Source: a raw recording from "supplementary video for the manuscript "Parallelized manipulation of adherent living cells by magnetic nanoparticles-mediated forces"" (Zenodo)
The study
Cells take up rhodamine-labelled, poly(acrylic acid)-coated iron-oxide nanoparticles (8 nm cores) by endocytosis and are plated on a PDMS-coated array of 100 µm nickel-iron (permalloy) pillars. External magnets (100 mT) magnetise the pillars, giving gradients of 1,000-10,000 T/m within tens of µm of two opposite edges.

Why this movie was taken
It is an author-selected example of rat PC12 cells, differentiated for 5 days with NGF, on poly-D-lysine-coated PDMS. Grey is transmitted light; red is nanoparticle rhodamine, uncalibrated. The black block at lower right is the top left corner of a pillar; the field runs vertically, so top and bottom edges are the poles. Red fringes on the pillar may not be cell signal. 37 °C, 5% CO2, about 0.53 µm per pixel. 130 frames, 5 min apart, 0 h to 10 h 45 min of a 24 h experiment, field on throughout. The whole view drifts about 22 µm right and slightly up over the first 11 frames. Compressed overlay; flat boxes cover labels. No nanoparticle-free or field-off control movie.

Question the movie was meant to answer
Do the loaded cells, or the red signal in them, change in position or shape over time, and does any change relate to the pillar?

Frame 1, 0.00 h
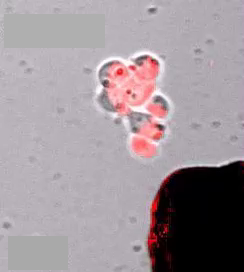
These are rat PC12 cells, a chromaffin-tumour line that responds to NGF through TrkA by leaving the cell cycle and growing neurites. They have endocytosed magnetic, rhodamine-labelled nanoparticles. In other cells such particles collect in endosomes and lysosomes, which dynein and kinesin move along microtubules and often hold beside the nucleus. The magnetised pillar should pull on each loaded vesicle, and through it on the cell, in competition with motors, cytoskeletal crowding, substrate adhesion and cell-cell contacts. Because the gradient falls steeply, cells closest to a pole should feel it most.

At the start, about seven or eight cells cling together in a clump, rounded and bright-edged, with no clear neurites despite five days of NGF. Neurites were probably lost at replating, and the cells seem weakly spread. The lowest cell lies roughly one cell diameter from the pillar's corner, near its upper pole.

Rhodamine fills much of most cells but leaves unlabelled caps in several, probably nuclei or vesicle-poor cytoplasm. In several cells the label already lies on the pillar-facing side, but for the upper cells that is also toward the clump's interior. With no pre-field frame, ordinary cell polarity explains this as well as magnetic pull.

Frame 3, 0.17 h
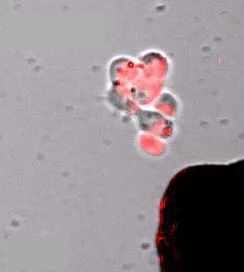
The cells are remodelling locally, but the clump is not being pulled as a whole toward the pillar. Once stage drift is discounted, the lowest cell, the one nearest the pole, holds its position. The clump's outer side, away from the pillar, draws inward by a few micrometres, probably through actomyosin contraction and cell-cell adhesion. There the left cell shows a fine process pointing away from the pillar, perhaps a filopodium or early neurite, or a retraction fibre left by the withdrawing edge.

A compact labelled body in the upper-left cell shifts about 3 µm away from the pillar and slightly toward the neighbouring cell, while a dark body in the clump's middle moves sideways. Such mixed directions suit motor transport or cell deformation better than magnetic pull. In the second-lowest cell, label becomes confined more to the outer end. Endosomes may be clustering there, but rhodamine is already dimming across the clump, and the fringe on the pillar has lost about half its signal, so photobleaching or a display threshold could leave only the brightest patches visible.

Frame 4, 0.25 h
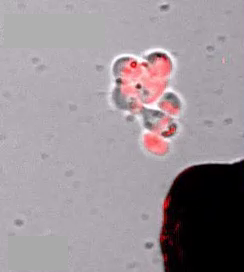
The label-rich organelles in the second-lowest cell seem to be rearranging within five minutes, while the cells stay anchored. Its compact rhodamine patch has opened into a curved band along the outer, lower margin, mixed with dark granules, so the clustering suggested earlier was not a steady build-up. Vesicle transport, cortical flow or rotation of that end of the cell could all do this. Part of the band now reaches toward the pillar side, but its centre hardly moves once drift is removed, so this is weak evidence for magnetic pull.

The lowest, nearest cell again holds its place and shape. The dark body in the clump's middle moves about a tenth of a cell diameter, largely away from the pillar, while the upper-left labelled body does not continue its earlier shift. The left cell is rounder and its fine process is now barely visible, which favours a transient filopodium or retraction fibre over a growing neurite.

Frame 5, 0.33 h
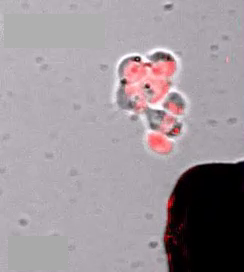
The upper cells are rearranging their contents while the clump stays anchored; once drift is removed, the lowest, nearest cell again keeps its place. The upper-right cell changes most: its rhodamine no longer reaches up the outer margin, leaving a label-free cap, and a brighter spot appears deeper inside. Inward vesicle transport toward the microtubule-organising centre, a turning cell or a slight focus change could each do this. The general dimming since the start would also clear thin cytoplasm first, so the cap need not mean that vesicles left.

The ring-shaped body in the upper-left cell moves about 3 µm away from the pillar, to the outer margin, and loses its rhodamine appearance. It was therefore probably an unlabelled body lying over labelled cytoplasm, so my earlier use of it as evidence about particle movement should be dropped. The central dark body moves about as far sideways. In the second-lowest cell, the labelled band becomes compact again with little net displacement, which suggests reversible local rearrangement rather than steady magnetic pull.

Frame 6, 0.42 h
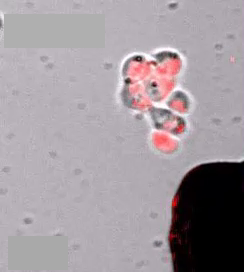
The loaded cells are redistributing their contents in several directions, with no net pull toward the pillar. Once drift is removed, the lowest, most exposed cell again keeps its place and shape, so adhesion and neighbour contacts still hold it.

The clearest change is in the clump's middle, where a rounded, nearly label-free region now surrounds the dark body, while rhodamine remains on the cell's outer side. This could be a nucleus or vacuole brought into view as the cell turns, or vesicles moving aside; a focus change is also possible. The dark body itself shifts slightly sideways.

In the upper-right cell, rhodamine again reaches part of the way up the outer margin, away from the pillar. That weakens the inward transport I suggested earlier. The lower-left cell's label extends further outward over formerly dark granules. The second-lowest cell's outer end becomes rounder, probably through cortical remodelling, while its brightest cluster stays nearly in place.

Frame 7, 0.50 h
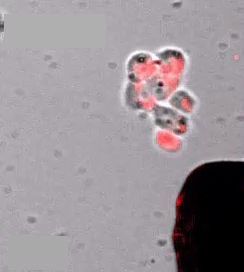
The loaded cells are dimming together while their contents shift a little, with no shared movement toward the pillar. Once drift is removed, the lowest cell, nearest the pole, keeps its place and its nearly uniform rhodamine, so steady anchorage still explains it best.

The small cell on the pillar side of the clump changes most. Its body stays put but becomes more angular, probably as cortical tension or adhesion shifts, while its label shrinks from a broad lower patch to a compact spot about a fifth of a cell diameter sideways. Endosomes may be clustering, as dynein-driven transport can produce, but the shift runs across the cell rather than clearly toward the pillar.

Label also thins in the second-lowest cell's centre, and withdraws in the lower-left cell to reveal dark granules, reversing its recent outward spread. The label-free region in the clump's middle widens. By now the visible signal is down by about a third overall, and the fringe on the pillar, which contains no vesicles to move, has lost more than half. Photobleaching or a drifting display threshold therefore probably accounts for much of this loss, and particles need not have left.

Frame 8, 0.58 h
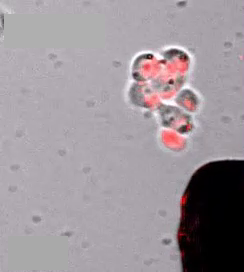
The cell in the middle of the clump reorganises most, while the clump stays anchored. Its rhodamine thins on the outer flank and appears along its lower margin, where it was nearly absent, as the dark body moves about 3 µm sideways, toward that flank. The cell or its contents may have turned, or endosomes may have been carried around the cortex. The new label is on the pillar-facing side, but the dark body moves across that direction and the lowest, nearest cell again keeps its place once drift is removed, so magnetic pull is not needed to explain this. A focus change could contribute.

In the second-lowest cell, paler label opens inward while dark granules gather at its lower end, continuing the reversible rearrangement there. The small cell rounds up and its label becomes smaller and paler, as the shared dimming would produce, so the clustering I suggested earlier is not supported. The ring-shaped body slides along the upper-left cell's margin toward its neighbour.

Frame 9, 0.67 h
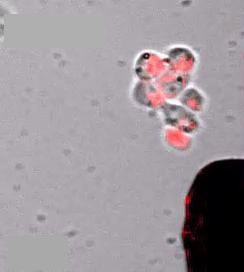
The cells keep turning over their contents while the clump stays anchored. Once drift is removed, the lowest cell, nearest the pole, again holds its place.

In the upper-left cell, the ring-shaped body reverses, sliding about a quarter of a cell diameter along the margin away from its neighbour, as the dark body lower on that margin moves up toward it. Because the two converge, the cell is not simply rotating as a unit; local cortical flow, motor transport or surface debris carried by the membrane could move them separately.

In the middle cell, the new lower-margin label thins to a faint rim, weakening any idea of pillarward accumulation. A rounded region with a dark centre stands out more clearly, probably a nucleus with its nucleolus, though a focus change could reveal it. The separate dark body continues sideways and slightly away from the pillar.

The second-lowest cell's label now partly encircles a pale area, and the small cell becomes angular again, both suggesting reversible remodelling.

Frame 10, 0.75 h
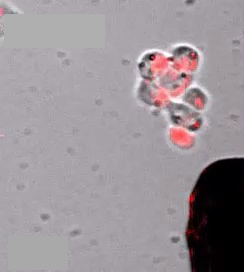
The clump stays anchored while its cells continue to redistribute their contents. Once drift is removed, the lowest cell, nearest the pole, again keeps its place.

In the middle cell, rhodamine thins above and now forms a broad crescent around the lower and outer margin of a wider pale region. This reverses the thinning I used to argue against pillarward accumulation, so that rim is fluctuating and cannot settle the question. Endosomes may have been displaced around a nucleus or vacuole as the cell turns, though focus could contribute. The nearby dark body moves the other way, but only by about 2 µm, away from the pillar.

In the upper-left cell, the ring-shaped body slides inward and its centre looks labelled again, as expected if it lies over rhodamine-filled cytoplasm; the lower dark body keeps climbing the margin. A similar ring with a labelled centre appears at the upper-right cell's outer margin, possibly a large vesicle or another overlying body.

The second-lowest cell's label again condenses at its outer end, continuing its reversible rearrangement.

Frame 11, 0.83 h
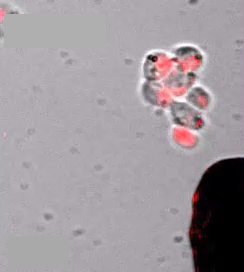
The cells keep rearranging their contents without moving as a clump. Once drift is removed, the lowest cell, nearest the pole, again keeps its place and its near-uniform rhodamine.

In the upper-left cell, the lower dark body finishes its climb, covering roughly a third of a cell diameter in five minutes to lie against the ring-shaped body, which moves much less. Its route along the margin, away from the pillar, suits cortical flow or motor-linked transport; surface debris carried by the membrane remains possible.

In the middle cell, the dark body moves sideways to the outer flank, where rhodamine thins, while the lower-margin crescent persists. Endosomes may have been displaced from that flank, or the dark body may simply mask them, so this is not clear pillarward accumulation. The upper-right cell's ring darkens and loses its labelled centre, favouring an overlying body or a focus change over a large loaded vesicle. The second-lowest cell's label stays clustered at its outer end, among denser dark granules.

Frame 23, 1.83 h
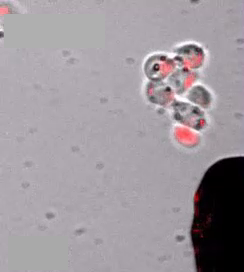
The middle cell is reorganising its contents around its periphery, away from the pillar, while the clump stays anchored. Its rhodamine crescent leaves the pillar-facing margin mainly between 1.0 and 1.5 h, travels about half a cell diameter up the outer flank, and then condenses there. The dark body beside it moves the same way around the cell, so rotation of the cell or a cortical flow carrying both probably fits better than independent vesicle transport. Whatever caused the earlier crescent, it was not lasting pillarward accumulation.

The lower-left cell gradually loses most of its inner label, gains a small patch at its outer margin by 1.83 h, and its dark body climbs inward. The small cell's spot fades almost completely. Most cells dim together over this hour, and the fringe on the pillar dims with them, so photobleaching or a display change probably explains the overall loss better than particles leaving. The lowest cell stays bright, but its centre is at the top of the display range, so it cannot show how far it has faded.

That lowest, most exposed cell keeps its place once drift is removed, as does its neighbour's outer cluster, and no neurites have appeared.

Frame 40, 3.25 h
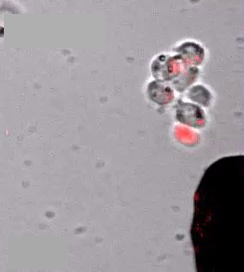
The upper-left cell is pressing into its neighbours. Its outer margin moves inward gradually, by about a quarter of a cell diameter, carrying its rhodamine with it. By 3.25 h the labelled end appears to overlap the middle cell. Actomyosin contraction and cell-cell adhesion would compact a clump this way; the motion runs across the pillar direction.

In the middle cell, the earlier flank-ward movement reverses. Between 2.33 and 2.50 h its label slides down the outer flank toward the pillar while the dark body moves over the top onto that flank, as a turning cell or cortical flow would carry them. The label then thins to a trace by 3.25 h. Because the other unsaturated cells and the pillar fringe are still fading too, that loss says little about where the particles went; it shows only that no visible pillarward build-up followed. The lower-left cell's outer patch travels inward and disappears by 2.75 h.

The small cell's label returned faintly at 2.33 h before fading again, so its earlier loss was probably partly focus or threshold. The lowest cell remains bright and anchored, its neighbour keeps its outer cluster, and no neurites appear.

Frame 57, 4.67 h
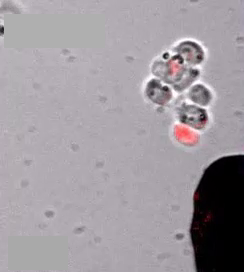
The upper-left cell is changing state as well as churning: near 4.25 h its outer part turns pale and its dark contents thin out, while the remaining label and granules lie in a rounded inner body against the middle cell. Local swelling or an early blister would do this; flattening and focus are alternatives. A dark body beside the rhodamine patch slips from the outer flank to the patch's lower edge by 4.17 h. A similar body then lies on its inner side at 4.42 h and near its top at 4.67 h. If these are one body, it has circled the patch, as rotation or cortical flow would carry it. The ring-shaped body creeps inward over a third of a cell diameter, then slides partly back after 4.42 h.

The second-lowest cell shifts a few micrometres, mainly sideways, as its granules regroup and its outer cluster spreads into a thin marginal band. That is local remodelling, with no lasting pillarward build-up. The lowest, most exposed cell stays anchored, and no neurites appear.

Rhodamine dims further in the upper-right and lower-left cells, and an off-cell speck also fades. This continues the shared fading, so it need not mean particle loss.

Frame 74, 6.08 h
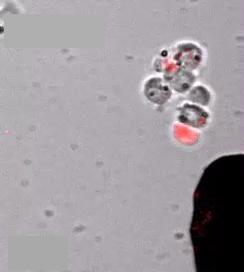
The upper-left cell is breaking down and may be dying. Its pale outer lobe shrinks, its smooth outline gives way by about 6.0 h to a small irregular granular mass, and movement of its contents falls to roughly half its earlier level. Its rhodamine, nearly flat until about 5.8 h, begins to brighten as this happens. Failing membranes and less-quenched dye from damaged endosomes could explain both, though contraction would also concentrate label and a focus change is possible.

The middle cell gains a clearer outline as its neighbour draws away, leaving the bright patch with the upper-left cell. The patch earlier overlapping both therefore probably belongs to the upper-left cell, so my earlier readings of label turning within the middle cell are less secure. The middle cell's dark body travels roughly half a cell diameter from the outer flank to the pillar-facing margin, mostly by 5.58 h, then stays near there. It shows no rhodamine and the neighbouring patch does not follow, so rotation or cortical flow fits better than magnetic pull.

In the upper-right cell, label returns by 5.17 h and curves around a pale centre by 6.08 h; an off-cell speck also reappears, so focus or display threshold matters there. The second-lowest cell's band condenses again, the lowest cell stays anchored, and no neurites appear.

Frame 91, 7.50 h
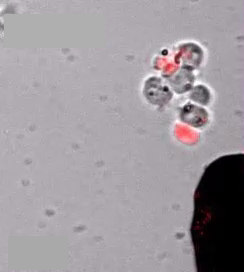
The upper-left cell goes on brightening in its collapsed form, strengthening the suspicion that it is dying. Its rhodamine roughly doubles between 6.1 and 7.5 h and covers its formerly pale outer end by 6.58 h, while its outline stays irregular and its contents move little. The lower-left, middle and small cells show almost no label throughout, so a general change in illumination or threshold cannot account for the rise. Leakage from damaged endosomes, with less quenching, or autofluorescence of a failing cell would fit better than vesicles being pulled; this movie cannot separate them.

In the upper-right cell, rhodamine fades from the pillar-distant and outer margins and strengthens on the inner flank, as a dark body moves down the outer margin, reverses briefly near 6.58 h, then reaches the lower edge. The label does not follow it, so whole-cell rotation fits poorly; separate motor transport or cortical flow is more likely.

The second-lowest cell's dark granules regroup repeatedly, leaving a ring-shaped body at its far end, away from the pillar, by 7.50 h. Its rhodamine fluctuates at the outer end and is weak but still visible there at 7.50 h.

The lowest, most exposed cell stays bright and anchored, and still no neurites appear.

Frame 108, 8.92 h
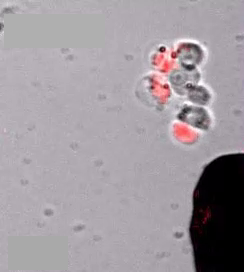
The lower-left cell is now swelling and probably dying by an oncosis-like route, after the upper-left cell's earlier collapse. By 7.75 h it is wider and paler, and from 8.17 h a smooth, clear blister bulges from its outer side while granular contents occupy the inner half. Water entry after loss of ion control, with membrane detaching from the cortex, would produce this; spreading or a large reversible bleb is less likely but not excluded. Nothing here shows whether particles, field or culture stress is responsible.

Its rhodamine appears faintly at about 8.0 h and then brightens steadily on that inner side. The two dark bodies barely move, so fluorescence is rising in place rather than label being dragged toward the pillar. Less quenching as endosomes rupture, autofluorescence or a focus change could contribute. The upper-left cell also keeps brightening.

The lowest cell stays put, but I attributed this too readily to anchorage: its uniform label and lack of internal movement, no more than the empty background shows, could also mean it is already dead. The second-lowest cell's granules still regroup, while the weak label at its outer end falls almost to nothing by 8.75-8.92 h. No neurites appear.

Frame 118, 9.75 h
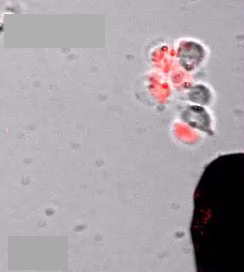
The middle cell is probably dying, the third neighbour to fail after the upper-left and lower-left cells. By 9.08 h it has lost its refractile outline and flattened, exposing a round body that is probably its nucleus. A clear blister now also surrounds the outer end of the already collapsed upper-left cell. Membrane failure and swelling would explain both. Rhodamine then rises in the middle cell from about 9.33 h around that stationary body. As in the lower-left cell, signal follows structural collapse, suggesting endosome rupture with dequenching, autofluorescence or spillover from neighbours, rather than magnetic transport.

The second-lowest cell is still active: its dark granules gather at the end away from the pillar, and by 9.58 h it extends a short process from the opposite end, longer by 9.75 h. That is the end where its last weak label lay, which drops below detection by 9.67 h. At 9.75 h a small peak also appears on the pillar's outline, although no thread is resolved across the gap. A thin filopodium or tether may already have reached the corner ahead of the thicker process. The process points roughly pillarward but carries no visible rhodamine, so magnetic guidance is unproven. The lowest cell remains bright and still.

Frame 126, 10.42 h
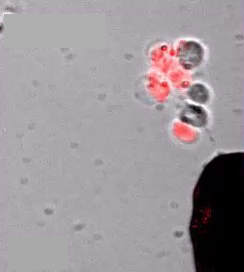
The second-lowest cell sends its process out to the pillar, then withdraws its body while a thin link stays behind. By 9.83 h the process has lengthened by about 9 µm in five minutes to meet the corner, exactly where the small peak on the pillar's outline appeared. By 9.92 h it has thinned to a straight thread, and the cell is round again by 10.00 h. The thread then fades and its visible part stops short of the pillar by 10.33 h, with a dark bead on it. The peak on the pillar's outline remains, however, so the far attachment probably persists and the missing stretch may only be too thin or out of focus.

That extension, roughly 110 µm/h, is far faster than the about 20 µm/h used for advancing PC12 neurites in other work [PMC3735603], making my early-neurite suggestion less likely. A transient protrusion that left a retraction fibre or membrane tether fits better.

This is the movie's clearest pillar-directed event. A loaded vesicle pulled outward could draw such a tether, but no rhodamine is visible in it and the body does not follow. A magnetic contribution is therefore possible but unproven.

In the middle cell, rhodamine spreads over the presumed nucleus by 10.08 h, consistent with continuing leakage or overlying signal. The lowest cell remains still.

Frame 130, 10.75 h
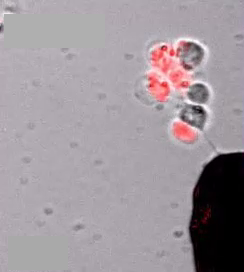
The second-lowest cell is still linked to the pillar, and its body now appears to take up the tension. The bead on the thread is still part-way along at 10.50 h; at 10.58 h a bead lies 6-7 µm further out, beside the pillar, and a thin straight thread is visible across most of the gap from 10.67 h. By 10.75 h the cell's lower corner is drawn to a point at the thread's base. The peak on the pillar's outline never disappeared, so an intact tether returning to focus is more likely than a second extension. If the bead is the same one, material is moving outward along it.

The pointed corner suggests either tension along the thread or actin pushing outward, as in the first extension. No rhodamine is visible there, and most dark granules stay at the opposite end, so magnetic pull remains possible but unproven. Dim label could escape detection after so much fading.

The damaged cells keep their label in place and the lowest cell stays still. At the end of the movie, pillar-directed change is confined to one unlabelled-looking process.

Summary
PC12 cells hold endocytosed particles in vesicles moved by motors and cortical flow. Magnetic pull must compete with these, with adhesion and with cell-cell contacts. Here the clump did not migrate: once drift is removed, the lowest cell, nearest the pole, stayed within about a micrometre from 0.83 to 10.75 h, with no internal movement above background, so it may be dead rather than anchored. During the first hours the other cells shifted their label in mixed, reversible directions; the middle region's crescent left the pillar side by 1.83 h. Over about 4 h rhodamine faded in all unsaturated cells, in the pillar fringe and in two other fields of the dataset, so bleaching or display explains much of the loss.

Three neighbours then failed in turn. The upper-left cell paled from about 4.25 h, collapsed near 6.0 h and brightened from then on; the lower-left cell swelled and blistered from 7.75 h; the middle cell flattened by 9.08 h. Rhodamine rose in each with or after its change of shape, probably through membrane failure and endosome rupture. From 9.58 h the second-lowest cell, still active, extended a process that reached the pillar corner by 9.83 h, then rounded up, leaving a thin tether. The contact mark on the pillar, present from 9.75 h, lasted to the end. No other neurite-like outgrowth was sustained.

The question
Partly answered. Cells and signal clearly change: label shifts and fades (0.00, 0.50, 0.83 and 3.25 h), then brightens in collapsing cells (6.08-10.75 h). The clump does not migrate to the pillar, and label shows no lasting pillarward build-up. The second-lowest cell's process and tether (9.58-10.75 h) are the one clear pillar-directed change. They arise from the end that held the cell's last visible label but carry no detectable rhodamine. The companion field shows a similar thread to its pillar from about 7.25 h, its base beside bright label. The event therefore recurs, but magnetic causation is unproven. Focus, fading, display saturation and the lack of field-off or particle-free controls prevent a firmer answer, and small forces on vesicles cannot be excluded.

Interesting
1. By 10.75 h the brightest cells are the damaged ones and the still, uniformly labelled lowest cell, while the refractile cells are dim. Rhodamine may therefore report dequenching or dead-cell autofluorescence more than particle dose. The rise is local, since the pillar fringe stays flat, but the cause is only moderately likely. Viability dye, spectral imaging, unlabelled particles and iron measurement would test it.

2. Three adjoining cells deteriorate one after another over roughly three hours, from about 6 h, away from the pillar, while nearer neighbours stay refractile. Released contents or shared stress could link them, but coincidence is possible; confidence is low. Time-lapse with propidium iodide and a lysosomal-integrity reporter, with and without particles and field, would show order and cause.

3. The tether drops from view and returns on nearly the same path while its mark on the pillar stays, and the cell's corner then sharpens. A persistent membrane tether under tension fits best; confidence is moderate to high for a physical link, low for magnetism. Membrane and actin labels, laser cutting and unmagnetised pillars would test it.

